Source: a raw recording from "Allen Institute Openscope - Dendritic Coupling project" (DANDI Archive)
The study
Awake head-fixed mice, free to run on a wheel, watch a screen while a dual-beam two-photon mesoscope records two depths of a visual cortical area at once. The collection was made to ask whether coupling between apical dendrites and cell bodies depends on how well visual input matches predictions; patterns are violated only in later sessions.

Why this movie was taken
It samples a session without violations. Female mouse 655580 (Rbp4-Cre;Camk2a-tTA;Ai93, 107 days old), lateromedial visual area; GCaMP6f in layer 5 pyramidal neurons, brighter when calcium rises. Left: nominal depth 14 µm, aimed at apical dendrites. Right: 349 µm, aimed at cell bodies. A bright cell can ghost at the same spot in the other panel. Blank screen 0 to 9.8 s, then Gabor sequences (four 0.3 s images, 0.3 s blank, every 1.5 s) to 50.1 s. The mouse runs throughout, 10 to 53 cm/s in 2.5 s means. Recorded at 9.5 Hz, 3 raw frames averaged per movie frame (160 frames, about 0.3 s each), so single images are barely resolved. Motion-corrected and denoised by the authors; fixed contrast set separately per panel; scale not recorded; view may be rotated or mirrored.

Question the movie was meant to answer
Does activity in either plane change over time, with the onset of the Gabor sequences or with running speed, and do the two planes change together?

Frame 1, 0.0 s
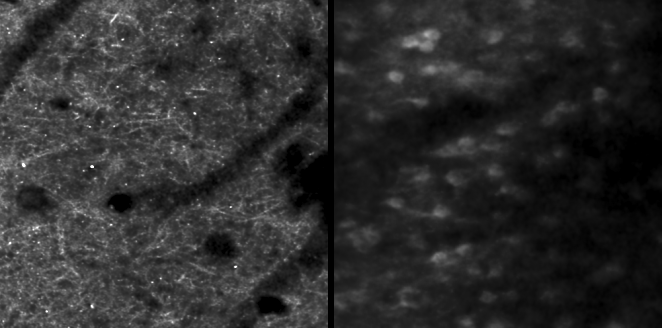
Layer 5 pyramidal neurons are being sampled at two ends of the same cell type. Their somata lie deep and integrate mainly basal and perisomatic input, while each apical trunk climbs to a tuft near the pia, where feedback from higher areas and neuromodulatory input arrive. In other work, backpropagating spikes and dendritic calcium spikes can couple the two compartments, and running can change cortical gain. The experiment asks whether tuft and soma calcium change together when Gabor sequences replace the blank screen, or as running speed varies. No sequence is violated here, so this is a baseline for that coupling.

At this moment the screen is blank and the mouse is running. The superficial plane is a dense felt of thin processes with bright puncta, probably tuft branches and spines or small cross-sections, interrupted by unlabelled blood vessels. The deep plane holds scattered, rounded somata of unequal brightness, with one tight cluster and a nearby single cell brightest; dark zones between them are probably vessels or shadows of vessels above. Brightness mixes GCaMP6f expression, resting calcium and recent spiking, so one frame cannot show which cells are active, nor which tuft branches belong to which somata.

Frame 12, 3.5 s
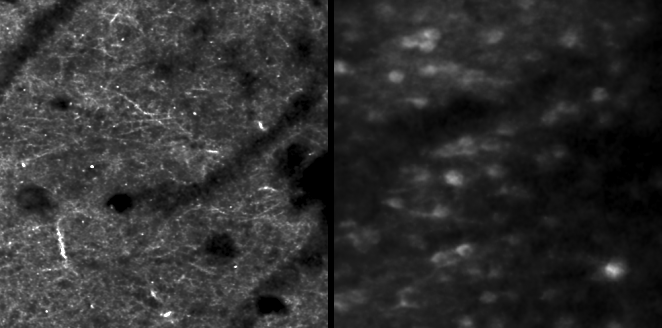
Individual layer 5 neurons are firing sparsely while the screen is still blank, so this activity needs no Gabor input. In the deep plane one soma flashes near 0.6 s, and a neuron beside a dark vessel-like zone flares near 2.2 s. A third soma, almost invisible at first, brightens from about 0.9 s, jumps at 1.9 s, fades by 2.8 s and is bright again now, probably from two spike bursts. The brightest cluster is not only a matter of expression: one of its members flares at 0.3 s and more weakly at 1.9 s, while another stays steady.

In the tuft plane, a long dendritic segment and short pieces well away from it light up together at 1.9 s, fade, and light again now. Both episodes coincide with the third soma's, though the segment dims sooner, as expected if thin dendrites clear calcium faster. They could share a cell, but the lateral offset is large and two coincidences cannot exclude common drive. A forked branch with a nearby piece joins only at 1.9 s. A second set of branches, dark then, lights only from 3.2 s, together with a mid-field soma that rises in the same frames. Several other somata are also brighter now, although the mouse is still running slowly on average, about 13 cm/s.

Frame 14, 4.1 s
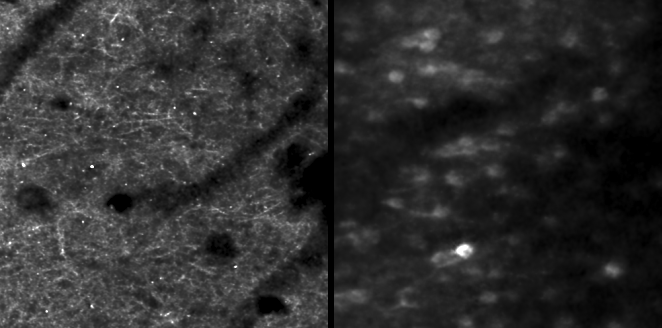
A different layer 5 neuron now fires strongly on its own, still with a blank screen. One soma of a touching pair goes from dim to the brightest in the deep plane by 3.8 s and remains bright at 4.1 s, while its partner barely changes. That jump within about 0.3 s, confined to one cell, probably reflects a spike burst rather than a shared shift in drive. The display is near its ceiling there, so the peak cannot be judged.

No tuft branch lights up with it. Its tuft may lie outside this thin plane, or backpropagating spikes may fade before reaching it; some layer 5 cells also have sparse tufts.

The earlier episode ends meanwhile. The tuft branches have largely dimmed by 3.8 s, whereas the third soma is still fading at 4.1 s, again fitting quicker calcium clearance in thin dendrites. Other somata that were brighter at 3.5 s also dim, so that rise was brief, not a sustained running effect.

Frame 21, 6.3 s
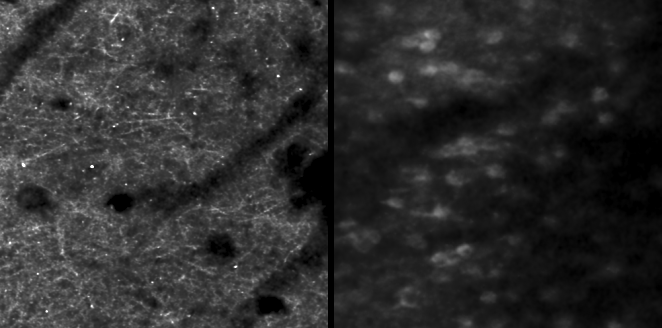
The strongly active layer 5 neuron is clearing its calcium load, with no sign of a second large burst. Its soma falls steeply from the near-ceiling peak by 4.4 s, pauses around 4.7 to 5.0 s, then falls more slowly, and by 6.3 s it is close to its partner's level. As it dims a ring with a darker centre appears, as expected if GCaMP6f is largely excluded from the nucleus. The slow tail probably reflects a large calcium load, perhaps with some continued spiking. Its touching partner brightens on its own at 4.4 s, while the first cell is already falling, so the two fire separately. The third soma has also faded, nearly gone by 5.7 s.

Sparse firing passes to other cells. Somata in two clusters brighten briefly around 4.7 s, and a previously dim soma near the edge of the deep plane is bright at 5.7 and 6.0 s, then drops by 6.3 s.

The tuft plane shows no matching branch-wide event. One punctum there climbs steadily from before that edge soma's flare and goes on rising as the soma fades, so it is no evidence for coupling. With the screen still blank, these asynchronous events look cell-specific rather than like a common running signal.

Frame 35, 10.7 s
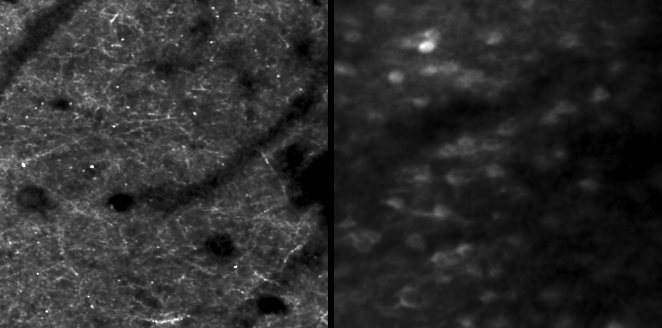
The Gabor sequences begin at 9.8 s, and the first second brings selective firing rather than a general rise in layer 5. One soma in the cluster that was brightest from the start creeps up from about 7.6 s, on the blank screen, and jumps at 10.4 s, while its neighbours stay steady. The late jump may be visually driven, but its earlier start and this single onset leave spontaneous firing equally possible. Running does not explain it well: the mouse averages 44 to 53 cm/s between 5 and 10 s, yet the deep plane is at its quietest so far in the second half of that period.

The tuft plane changes before the stimulus: by 8.5 s a branch and a separate short segment, both beside vessels, brighten on a blank screen, peak at 8.8 s and fade. No soma clearly follows them, so they may belong to cells outside the deep plane. At 10.7 s a different curved dendrite and a piece well away from it light up, with the branch rising again but not the short segment. This comes one frame after the cluster soma's jump and far from it laterally; one coincidence cannot separate a shared cell from shared input.

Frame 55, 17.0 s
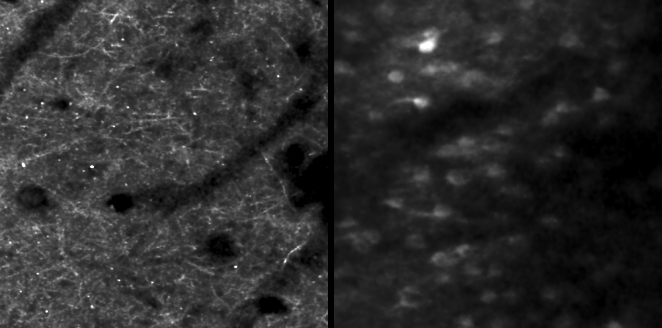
Layer 5 stays sparsely active through several Gabor sequences, with no field-wide rise in either plane. The neuron beside the dark vessel-like zone, which also fired on the blank screen near 2.2 s, flares from 16.1 s together with a thin process leaving its soma, peaks at 16.4 s, dims and is edging up again by 17.0 s. This is probably a spike burst whose calcium signal extends into a proximal dendrite, basal or apical. The cluster soma dims slowly after 11.0 s, starts up again at 15.8 s, a frame before that neuron, and levels off by 16.4 s, so the two nearly share an onset but not a time course.

In the tuft plane the curved dendrite is nearly dark by 11.7 s. The branch and short segment beside vessels brighten together at 11.7 s, dim, and brighten again at 14.8 s. With their joint rise before the stimulus, this repetition suggests one parent cell or common input rather than a need for Gabors. A soma at the deep plane's edge flares at 11.3 and again at 13.9 to 14.2 s, each time shortly before the pair peaks, but it was silent when they lit at 8.8 s, so it is only a weak candidate. The pair is much dimmer when the two other somata rise near 16 s. Another edge soma flashes at 12.9 s without an obvious tuft partner.

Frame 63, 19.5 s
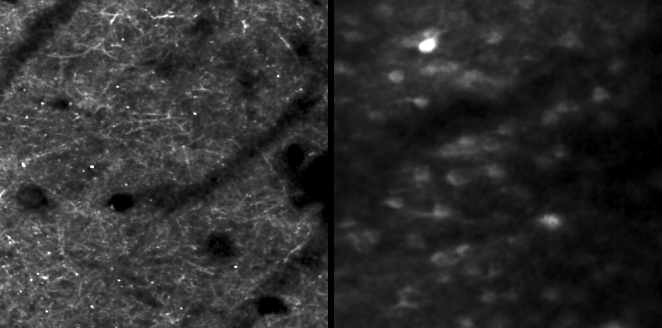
One layer 5 neuron bursts again while tuft calcium follows its own schedule. The soma beside the vessel-like zone jumps to near ceiling at 17.3 s, its process brightening with it, then fades until 19.5 s. Its two flares fall near consecutive sequence onsets (15.8 and 17.3 s), but the second was already starting at 17.0 s, it showed no clear flare in earlier sequences, and it also fired on the blank screen, so visual locking is only possible.

By 18.0 s a curved tuft dendrite and nearby short branches light up together; more pieces join across a vessel at 18.3 s, the most extensive tuft event so far, and the dendrites have mostly faded by 18.9 s. This is probably one or a few tufts with a dendritic calcium spike or backpropagated burst. They brighten as the bursting soma declines and before the cluster soma's next rise at 18.6 s, so neither is a convincing parent. A soma-shaped patch that lingers there, at the cluster soma's own position and tracking it, is probably that soma ghosting into the tuft plane rather than tuft calcium.

Another branch peaks at 18.9 s. At 19.5 s new tuft branches and scattered puncta brighten as a previously dark soma flashes; some puncta started earlier, so shared origin is unproven.

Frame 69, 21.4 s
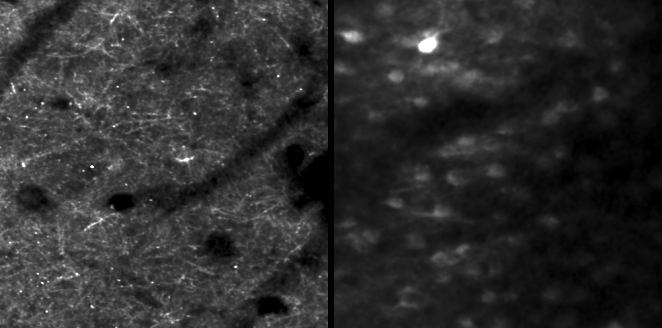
Calcium now rises in both planes at nearly the same moment. By 21.1 s a previously dim soma near the edge of the deep plane brightens abruptly, and three separate tuft segments, two beside vessels and one near the tuft plane's edge, light up in the same frame. All are still visible at 21.4 s, two of the tuft pieces slightly dimmer. A shared parent cell is possible but unproven: the segments lie far apart, and the cluster soma starts to brighten again at the same time, so common input would also fit. This falls about 0.8 s into a sequence, so nothing ties it to sequence onset.

The cluster soma had eased slightly by 20.5 s, then climbs further by 21.4 s as a thin process beyond it becomes visible, probably a renewed burst on calcium not yet cleared.

The soma that flashed at 19.5 s fades by 20.5 s. The tuft branches active with it have dimmed by 20.2 s, again sooner than the soma. The short segment beside a vessel, which had repeatedly lit with its companion branch, briefly brightens then without it, so the two can also act apart.

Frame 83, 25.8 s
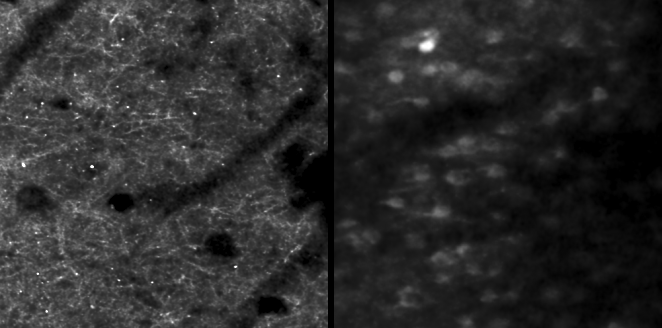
Layer 5 is now mostly clearing calcium, and the tuft plane is quiet. The three tuft segments that lit up at 21.1 s are already close to background by 21.7 s. The edge soma has dimmed sharply by 22.1 s and is near baseline by 23.0 s, the same order of decay as before. No new branch-wide event appears through 25.8 s, although sequences begin at 21.8, 23.3 and 24.8 s and the mouse keeps running at about 40 cm/s, so neither is enough to drive the tufts here.

The cluster soma behaves differently: it peaks near 21.7 to 22.1 s and then declines smoothly, its saturated core shrinking frame by frame, with only part of the signal gone by 25.8 s. Its signal takes about 4 s to halve, against roughly 0.6 to 1 s after earlier bursts in other cells, although saturation hides the true peak. The cell probably kept firing at a falling rate or carried a very large calcium load. The only tuft-plane signal that lasts with it is the soma-shaped ghost at its own position, so this prolonged event has no sustained tuft partner in view.

A soma beside the vessel-like zone shows a clearer process by 25.2 s, and neighbouring cells look sharper, but a slight focus shift could explain both.

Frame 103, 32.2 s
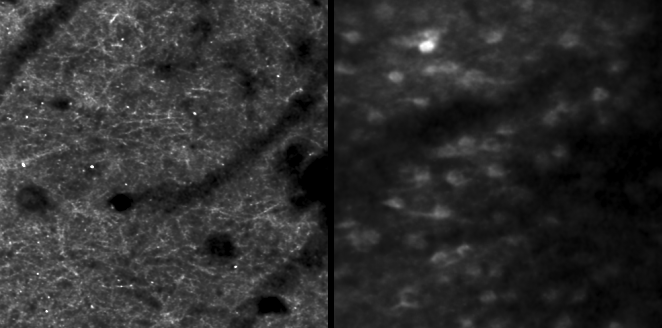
The layer 5 neuron beside the vessel-like zone, the one that flared near 16 and 17 s, bursts again. Its soma and attached process jump together by 27.4 s, peak at 27.7 s and have dimmed strongly by 28.7 s, while neighbours hold steady. A smaller second burst follows at 29.3 to 29.6 s, and the cell is near baseline by 31.5 s. The main rise begins before the 27.8 s sequence onset, so that onset cannot have triggered it; the second falls at an onset, but most sequences evoke no flare. The case for visual locking weakens.

The cluster soma keeps clearing calcium until about 30.6 s, apart from a small bump near 29.0 s, then jumps back to near ceiling by 32.2 s, late in a sequence, so this is probably a fresh burst. The edge soma that rose with three tuft segments at 21.1 s bursts just as strongly at 30.6 s, and none of those segments lights up. That weakens a shared cell, although a burst need not invade the tuft every time.

The tufts otherwise show small changes. The branch and short segment beside vessels light together again at 26.2 s, and the branch alone at 30.6 s, with no clear somatic partner for the pair.

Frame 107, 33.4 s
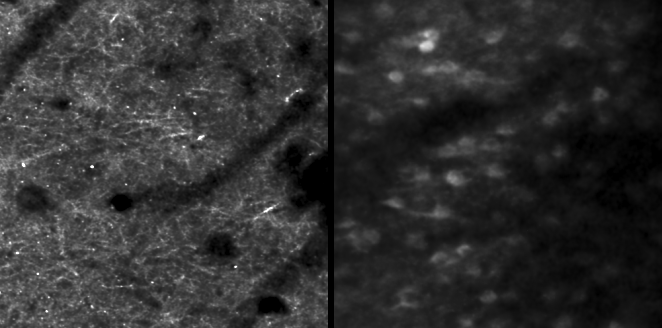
Several stretches of tuft now take up calcium almost together, ending the quiet of recent seconds. At 33.4 s a short thick piece, a straight dendrite across the large vessel from it and a segment beside that vessel all brighten within one frame, along with fine branches near the first piece. Such abrupt, separated activation fits one broad tuft with a dendritic calcium spike or backpropagated burst, but several cells sharing input would look the same.

In the deep plane, a mid-field soma starts to rise weakly from 32.8 s and climbs further at 33.4 s, making it a candidate parent. The same soma rose with tuft pieces in this region at 3.2 to 3.5 s on the blank screen, so this is a second coincidence. Those were different pieces, however, and they stay dark now, so a single tuft that always fires as a whole does not fit easily. The cluster soma is instead clearing calcium, leaving its ceiling after 32.8 s, and its immediate neighbours stay steady, so a fresh burst there is an unlikely source.

The tuft event comes about 1.1 s into a sequence that began at 32.3 s, and most of both fields stays unchanged, so neither Gabor onset nor a general running effect explains it well.

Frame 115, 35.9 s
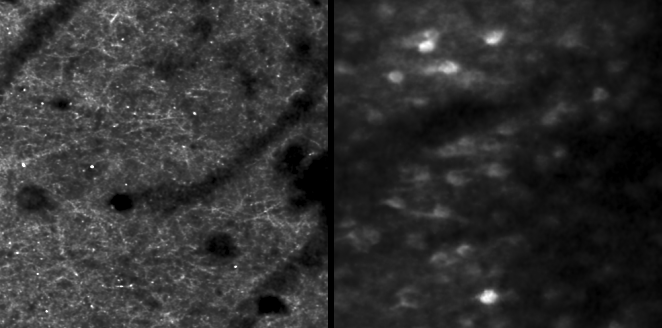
Several separated layer 5 neurons now fire almost together, without an obvious tuft event. By 35.9 s, about 0.6 s into the sequence that began at 35.3 s, somata at opposite ends of the labelled field jump within one frame, a neuron in the band of cells near the cluster flares again, and the cluster soma brightens. Shared input, visual or running-related, probably helps align them, and the mouse is faster on average after 35 s (42 cm/s) than just before (22 cm/s). But most neighbours stay unchanged and earlier sequences gave no such group response. The neuron in the band had already flared at 34.7 s and dimmed by 35.0 s, so its rise now is probably a second burst. The neuron beside the vessel-like zone stays silent.

The earlier coincidence between planes grows stronger: the mid-field soma peaks at 33.7 s while the tuft segments are still lit, and both are near baseline by 34.4 s. This matching rise and fall makes that soma a better candidate parent, although common input remains possible. A second tuft event follows at once: at 34.0 s two or three other pieces light together, and they are nearly gone by 34.7 s. No soma jumps with them; the band neuron only begins to rise at 34.4 s, after they peak.

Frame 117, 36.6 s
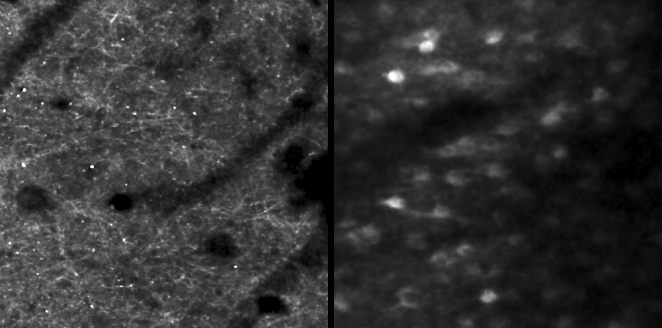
Firing in layer 5 passes from one small group of neurons to another within about 0.6 s. The cells that jumped together at 35.9 s now clear calcium at different rates: the neuron in the band near the cluster is already fading at 36.3 s and much dimmer by 36.6 s, while one of the distant somata holds until 36.3 s before dimming. The cluster soma peaks a frame later than the others and has lost about 40% of its rise by 36.6 s. Their shared onset therefore probably did not reflect equal bursts, though prior calcium load also affects decay.

Meanwhile an isolated round soma near the cluster climbs in two steps to near ceiling, and a distant soma beside a long thin process brightens in parallel; several dimmer cells rise in the same frames. These rises come late in the sequence and the two main cells are still bright in the following blank, so they could be responding to later Gabors, but a single late rise cannot show that. Activity is now broader than in the preceding tens of seconds, and the diffuse signal of both planes is also slightly raised, which points to a passing increase in shared drive.

In the tuft plane, scattered puncta brighten from 36.3 s without a branch-wide event. That timing is only weak evidence for coupling to any one soma.

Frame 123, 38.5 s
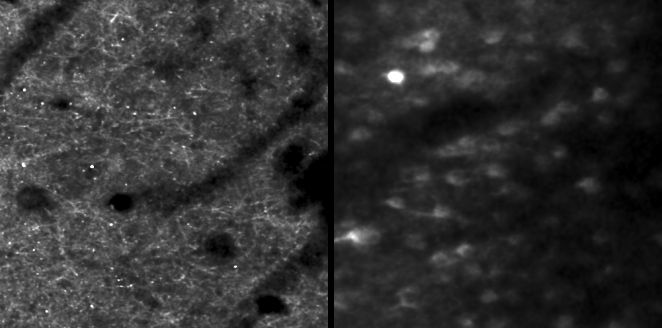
Layer 5 is in a busier spell, with firing moving between neurons and one cell bursting twice, while the tufts stay nearly silent. The isolated round soma clears most of its calcium by 37.2 s, holds a plateau, then jumps to ceiling at 38.1 s and stays bright. Its two rises come about 0.9 to 1.3 s into consecutive sequences, which modestly favours a response to the later Gabors, although earlier sequences gave no such flare.

Other cells act at different phases. The soma of the close pair that burst alone at 3.8 s on the blank screen flares at 36.9 s, just after the 36.8 s onset, and is nearly back by 37.8 s; a neuron at the deep plane's edge and its short process light up at 38.5 s, just after the next. Dimmer somata brighten at 37.8 and 38.1 s. With such scattered timing, no common onset dominates. Yet roughly three times as many cells are active per frame as over most of the recording so far, and the diffuse signal of both planes is raised. The mouse is running faster than before 35 s, but earlier running at similar speed brought no such spell.

The scattered tuft puncta fade over about a second, a short piece flickers near 36.9 s, and no branch-wide event accompanies the strong burst at 38.1 s. This soma's tuft may be out of view, or its spikes may not invade it.

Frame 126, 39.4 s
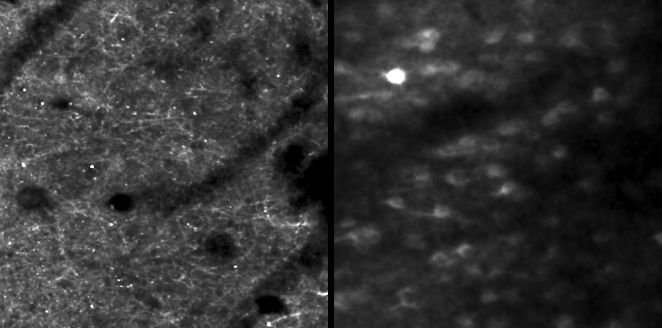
One layer 5 neuron now repeats its burst at a similar phase of a third consecutive sequence. The isolated round soma clears some calcium through 39.1 s, then jumps back to ceiling at 39.4 s, about 1.1 s into the sequence begun at 38.3 s. Its previous two rises came 0.9 to 1.3 s after onset, so a response to the later Gabors is now more plausible, though an internal rhythm of similar period could do the same. The edge neuron and its process have largely faded by 39.1 s. The busy spell continues, with many cells active and both planes' diffuse signal still raised.

Tuft calcium returns in two steps. Starting weakly at 38.8 s and strongly at 39.1 s, a short branch near the large vessel and a few separate pieces light up; by 39.4 s that branch has dimmed, and an adjoining stretch and a piece farther along are bright. The first step comes while the round soma is still dimming, so it is an unlikely source. The second coincides with its burst, but also with a mid-field soma, the one that flashed at 0.6 s, and a long thin deep process lighting up. The parentage stays unresolved, and two different cells' tufts are possible. A faint round patch at the round soma's own position in the tuft plane is probably its ghost, not tuft calcium.

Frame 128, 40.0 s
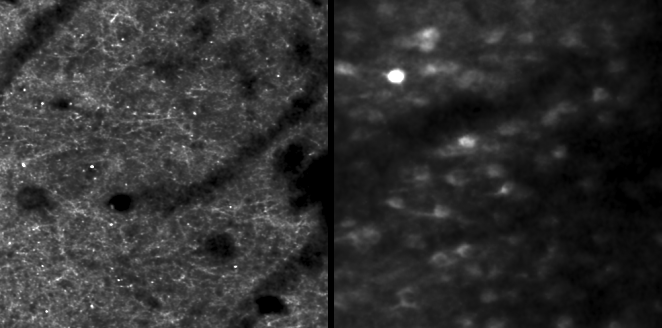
Another layer 5 neuron fires while the tufts go quiet. A soma on the far side of the vessel-like zone from the neuron that flared earlier, and distinct from it, jumps by 39.7 s and stays bright at 40.0 s, with surrounding cells largely unchanged, so this is probably a cell-specific burst. The rise straddles the 39.8 s onset too closely to call it evoked. The neuron that flared near 16, 17 and 27.7 s itself stays silent. A soma at the deep plane's edge brightens by 40.0 s.

The tuft stretch and the farther piece lit at 39.4 s dim by 39.7 s and are near background at 40.0 s, without a new branch-wide event. The long thin deep process fades over the same interval, which keeps it a candidate for the same cell, though thin dendrites clear quickly anyway. The isolated round soma stays at ceiling, so renewed firing and slow calcium clearance cannot be separated there. Its ghost persists in the tuft plane beside these fading branches and should not be read as a lasting tuft signal.

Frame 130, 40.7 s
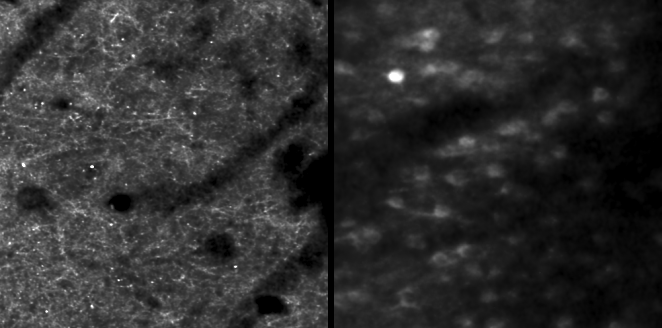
Layer 5 is mostly clearing calcium in the first 0.9 s of the sequence that began at 39.8 s, and the tufts stay quiet. The neuron that jumped at 39.7 s, across the vessel-like zone, dims at 40.3 s and again by 40.7 s, and the edge soma fades over the same frames, so neither shows a further large burst as the Gabors continue. A small compact mid-field signal drops faster, nearly gone by 40.3 s, probably because it had a smaller calcium load or is partly a thin process.

The isolated round soma is slowly leaving its ceiling: its saturated core shrinks slightly at each step. That favours clearance over strong renewed firing, though saturation hides the size of the fall. Its earlier bursts came 0.9 to 1.3 s after onset, so the next moments test that phase.

The shared elevation of recent seconds is now subsiding: the mean signal of both planes falls together from 39.4 s. The mouse keeps running at about 50 cm/s, so running speed alone did not hold it up. A neuron farther along the vessel-like zone brightens modestly by 40.7 s, with no branch-wide tuft event alongside it.

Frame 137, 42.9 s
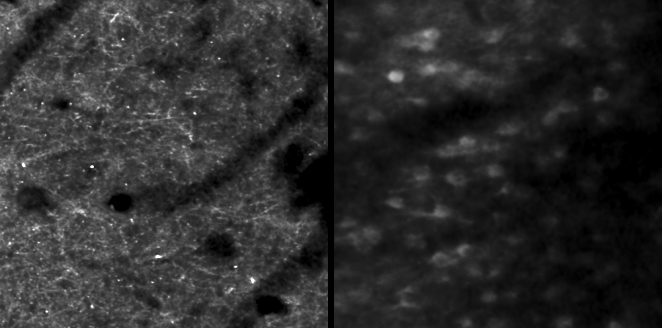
The round layer 5 soma lets its calcium clear without another burst, which undercuts the case for visual locking. It leaves its ceiling by about 41.3 s and keeps dimming to 42.9 s, with no jump 0.9 to 1.3 s into the sequences begun at 39.8 and 41.3 s, so its three earlier bursts at that phase may have been a chance run or depended on a passing state. The broader rise across both planes has also subsided, which fits the second reading.

Elsewhere firing stays brief and asynchronous: one soma near the deep plane's edge flashes at 41.0 s, another at 41.3 s, and a cell beside the vessel-like zone flares at 41.6 to 41.9 s and is back by 42.6 s.

Tuft calcium then rises around a sequence's end. By 42.6 s a short branch and several pieces some distance away light up together, and all persist at 42.9 s. The branch was already modestly raised before this. No soma jumps with them; one in the bright tissue near the round cell is only modestly brighter, at 42.6 s. Their parent may lie outside the deep view, or the event may be largely dendritic.

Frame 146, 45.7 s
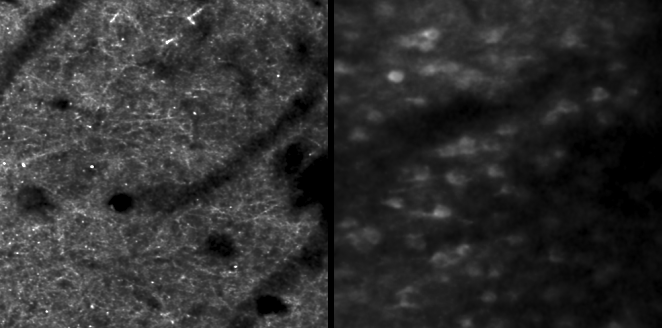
Strong tuft calcium appears without a matching somatic jump, while layer 5 somata fire briefly at other moments. At 45.4 s, from nothing at 45.1 s, a forked branch and a nearby collinear-looking piece light up, and both are still bright at 45.7 s. The same two pieces had lit together at 1.9 s on the blank screen, so they probably belong to one tuft, or share a local input, and need no Gabors. The soma at the long thin process rises at 44.8 s and peaks at 45.1 s, just before them, but it was silent at 1.9 s. A member of the brightest cluster rises slightly at 45.4 s, as it did at 1.9 s, yet it flared more strongly at 0.3 s without the fork, so neither is a firm parent.

The earlier tuft group ends together by 43.5 s: its pieces fade to background, and the short branch falls back to the modestly raised level it had before the event. A single shared event therefore still fits. The soma in the bright tissue dims over about the same time, which keeps it a possible parent.

A small mid-field neuron flashes at 44.1 s, the one that also fired near 0.6 and 39.7 s, then a vessel-side soma at 44.8 s that is nearly back by 45.7 s. The round soma gives no burst in two more sequences, further weakening its apparent phase preference.

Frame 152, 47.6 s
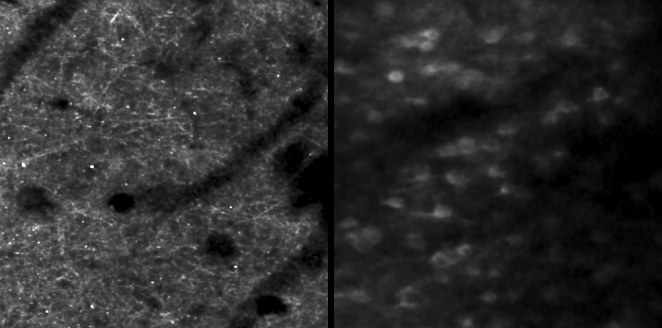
Layer 5 mostly clears calcium, and the two planes again run on different clocks. The forked tuft branch and its nearby companion piece dim together by 46.0 s and are nearly gone by 46.3 s, which supports one tuft or a shared input. The soma with the long thin process fades more gradually through 47.6 s. Slower somatic clearance keeps it a possible parent, but its earlier onset still makes the link weak. The short tuft branch from the earlier group stays faintly visible but drifts down, probably slow clearance or resting calcium rather than new events.

The small mid-field neuron that flashed at 44.1 s then fires again: its soma rises by 47.0 s, peaks at 47.3 s and has largely dimmed by 47.6 s. The rise starts before the 47.3 s sequence onset, so that onset cannot have triggered it. A member of the brightest cluster also flares at 47.0 s and fades by 47.6 s. The forked branch stays dark then, which weakens that cell as its parent. A tiny tuft piece flickers at 46.7 to 47.0 s, too weak to argue for coupling. The round soma only dims slowly, and the sequence begun at 45.8 s brings no field-wide response.

